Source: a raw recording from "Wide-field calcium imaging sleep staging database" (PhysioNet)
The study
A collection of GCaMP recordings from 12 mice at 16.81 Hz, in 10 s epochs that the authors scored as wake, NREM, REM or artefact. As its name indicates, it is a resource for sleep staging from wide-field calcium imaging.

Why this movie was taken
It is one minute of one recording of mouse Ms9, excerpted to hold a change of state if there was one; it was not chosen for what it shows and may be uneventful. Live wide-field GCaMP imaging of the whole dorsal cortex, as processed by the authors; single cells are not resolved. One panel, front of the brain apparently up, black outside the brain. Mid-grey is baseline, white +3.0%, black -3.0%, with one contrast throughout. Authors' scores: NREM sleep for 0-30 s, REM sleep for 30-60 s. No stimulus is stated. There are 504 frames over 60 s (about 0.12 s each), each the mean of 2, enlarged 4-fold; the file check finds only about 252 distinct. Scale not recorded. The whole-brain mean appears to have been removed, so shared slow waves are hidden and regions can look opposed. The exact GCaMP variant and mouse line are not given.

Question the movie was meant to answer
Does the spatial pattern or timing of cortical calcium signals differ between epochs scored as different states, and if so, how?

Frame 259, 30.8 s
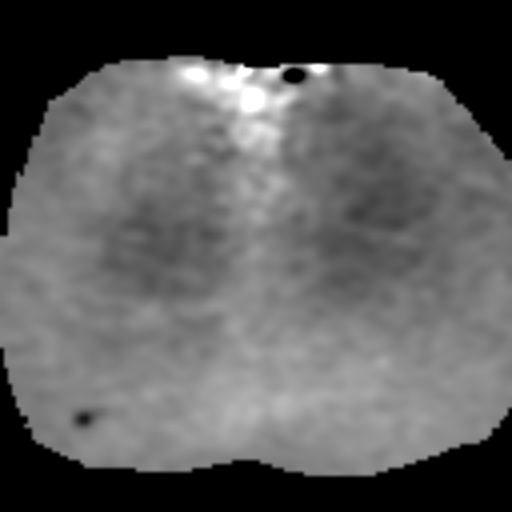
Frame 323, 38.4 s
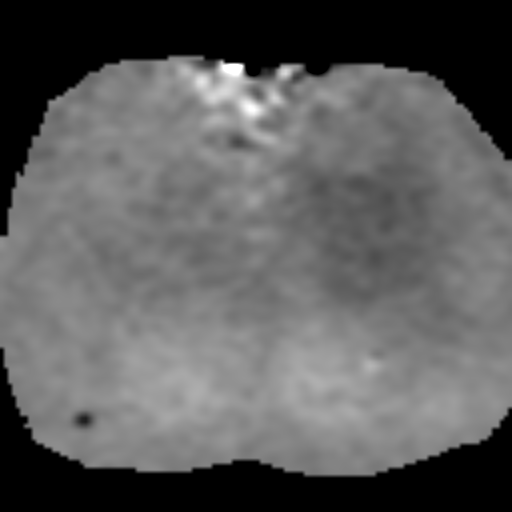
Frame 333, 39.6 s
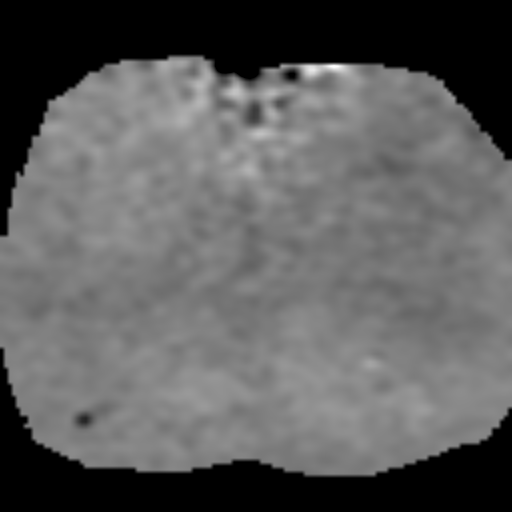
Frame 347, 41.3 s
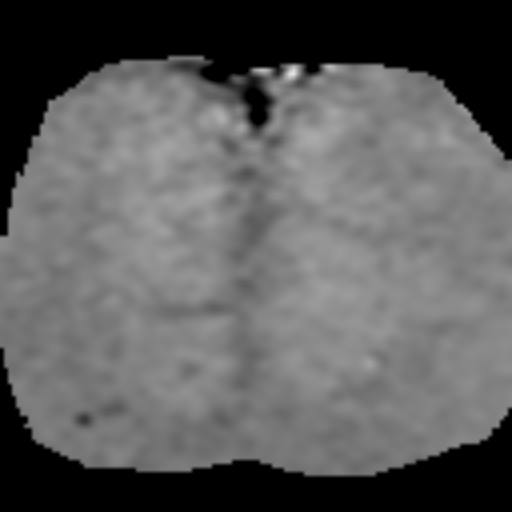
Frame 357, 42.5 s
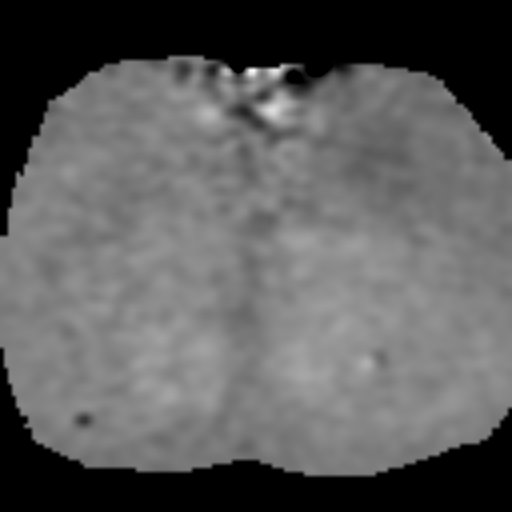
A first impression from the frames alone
Two REM maps ten to twenty seconds apart look like opposite signs of one cortical axis. Seen: at 32.4 s oblique low zones run from medial frontal to lateral cortex on both sides, with a bright midline and raised posterior cortex. At 53.0-54.6 s oblique frontolateral zones are raised, while a medial wedge wider than the sinus and posterior cortex are low. The layouts are roughly sign-reversed, though the later frontal peak lies further forward. Inference: REM here may move back and forth along one axis, a medial-posterior (default-mode-like) network against lateral sensorimotor cortex, instead of having one characteristic map. Mean removal favours opposition but does not dictate this geometry.

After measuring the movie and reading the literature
Late "REM" map reversal may be waking
Two brain-activity maps 20 seconds apart in one mouse's REM-scored sleep are roughly opposite, but the second map appears in none of 120 REM seconds from four other mice and in waking in three of them, so it may mark an arousal; another recording of the same mouse does not confirm this.

What cannot be settled comes first. There are no EEG, EMG or pupil traces, no raw fluorescence and no second REM bout of this mouse, so neither arousal nor the effect of mean removal can be tested directly.

The opposition the reader saw is there. With vessels and midline masked, the maps at 32 s and 53-54.7 s correlate at -0.52, in both hemispheres; wider averages reach -0.77. Posterior cortex goes from high to low and frontolateral cortex from low to high. The medial wedge does not reverse: only the midline column does, and the tissue beside it is low in both maps.

The claim that REM moves back and forth along one axis is not supported. There is a short dip near 41 s and one lasting crossing near 47-48 s, with a different, medial-parietal map at 42-47 s. Opposed pairs this strong arise in 17% of surrogates with the same spectra and components. Processing could contribute: mean removal forces some areas low when others are high, though uniform subtraction cannot change a spatial correlation, and this minute was excerpted to hold a change of state.

The later map resembles waking in other mice. It matches 0 of 120 REM seconds from four mice and 44 of 120 waking seconds, but 28 of those are from Ms12. Within each of the three movies holding both states, waking is the more similar. Ms1 and Ms12 move towards it as scored REM ends, Ms1 about 15 s late. I infer, at about 50%, that Ms9 was arousing by then.

Several results speak against this. In Ms9_fc1, the same mouse, waking and NREM match equally, 7 of 30 each. The authors score REM throughout, and an image-motion proxy, itself insensitive, shows no step. Ms3 too changes map inside scored REM, from one like its wake to its opposite, which may mean late scores or variable REM. Map A is no REM signature: it is as common in Ms2 NREM and absent in Ms12 REM. Blood volume may also contribute, since the change is mostly below 0.1 Hz and the sinus follows it, while vessels dilate in REM and constrict on waking.

The nearest paper opened, PMC9653484, already describes REM-like and REM-opponent maps of this layout, 23:1 in REM and 1:3.2 in wake, with opponent events in microarousals. The dataset's own paper was not found. What could be new is one turn to the opponent map in unbroken REM, in 1 of 5 REM movies, cause untested.

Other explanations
1. A REM substate or REM-opponent episode without arousal (about 25%). For: authors' score, no motion step, failed same-mouse wake test, opponent maps occur in REM at 1 in 24 of such events, and Ms3 also changes map within scored REM. Against: 0 of 120 other REM seconds are B-like.
2. Residual blood volume or baseline drift as the main source (about 20%). For: REM variance is mostly below 0.1 Hz (0.073 against 0.009 at 0.1-0.5 Hz), the sinus column follows the axis at 0.78, and vessels dilate in REM and constrict on waking. Against: PC1 keeps a similar geometry at 0.1-0.5 Hz (0.73 with Ms2 PC1) and 0.5-4 Hz (0.64); sinus minus flank 0.26 and branch vessel -0.11 follow it weakly. That similarity concerns the axis, not the slow reversal itself, so the rival is not excluded.
3. Mean removal as the cause of the geometry (about 5%). A uniform subtraction leaves spatial Pearson r unchanged, by mathematics, but forces opposite signs about zero; a per-pixel regression could reshape maps. Not testable.
4. Selecting two extremes of slow drift: opposed pairs this strong arise in 17% of surrogates. This weakens the correlation as evidence for an axis, whatever the cause.

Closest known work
PMC9653484 (opened), nearest. Same: wide-field GCaMP in head-fixed mice with global-signal regression; REM-like map (medial high, sensorimotor low) and REM-opponent map (sensorimotor high), one axis changing sign. Captions of Fig. 4a-b and 5a, c, d, e indicate maps, time courses and state counts. Differs: other laboratory; the sign change is stressed in NREM, REM is 23:1 REM-like; the passages read describe no roughly 20 s turn late in a REM bout. Left as possibly new: only that single turn, if no arousal occurred.
PMC9941497 (passages opened): arterioles dilate in REM and constrict on waking; supports the vascular rival, no cortical calcium map reversal in the passages seen.
PMC7758068 (passages opened): haemodynamic changes across sleep states; no map reversal in the passages seen.
PMC13692555 and PMC13270127 (not opened; titles and abstract openings): infraslow rhythms in human REM and brainstem dynamics before REM; not cortical map reversal.

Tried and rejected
Motion proxy: uninformative, since it rises with waking in Ms1 but not clearly in Ms12. A single 'REM map': rejected, because A-like seconds in REM are Ms2 25 of 30, Ms1 11, Ms3 4, Ms12 0, and A is as common in Ms2 NREM (26 of 30), so A is not REM-specific. The third map resembles Ms12 REM (0.52) but not consistently the REM of other mice (0.24, 0.16, -0.07). State-difference axes from three mice with REM and wake agree only moderately (0.26-0.77) after a rough bounding-box alignment; shifts of up to 8 pixels did not change the direction. Undoing mean removal: impossible from the file. An unopened folder, other3, was present; only its summary line and mask overlap were printed in a check, and it was not analysed. The first loading script failed on a print format and was rerun.

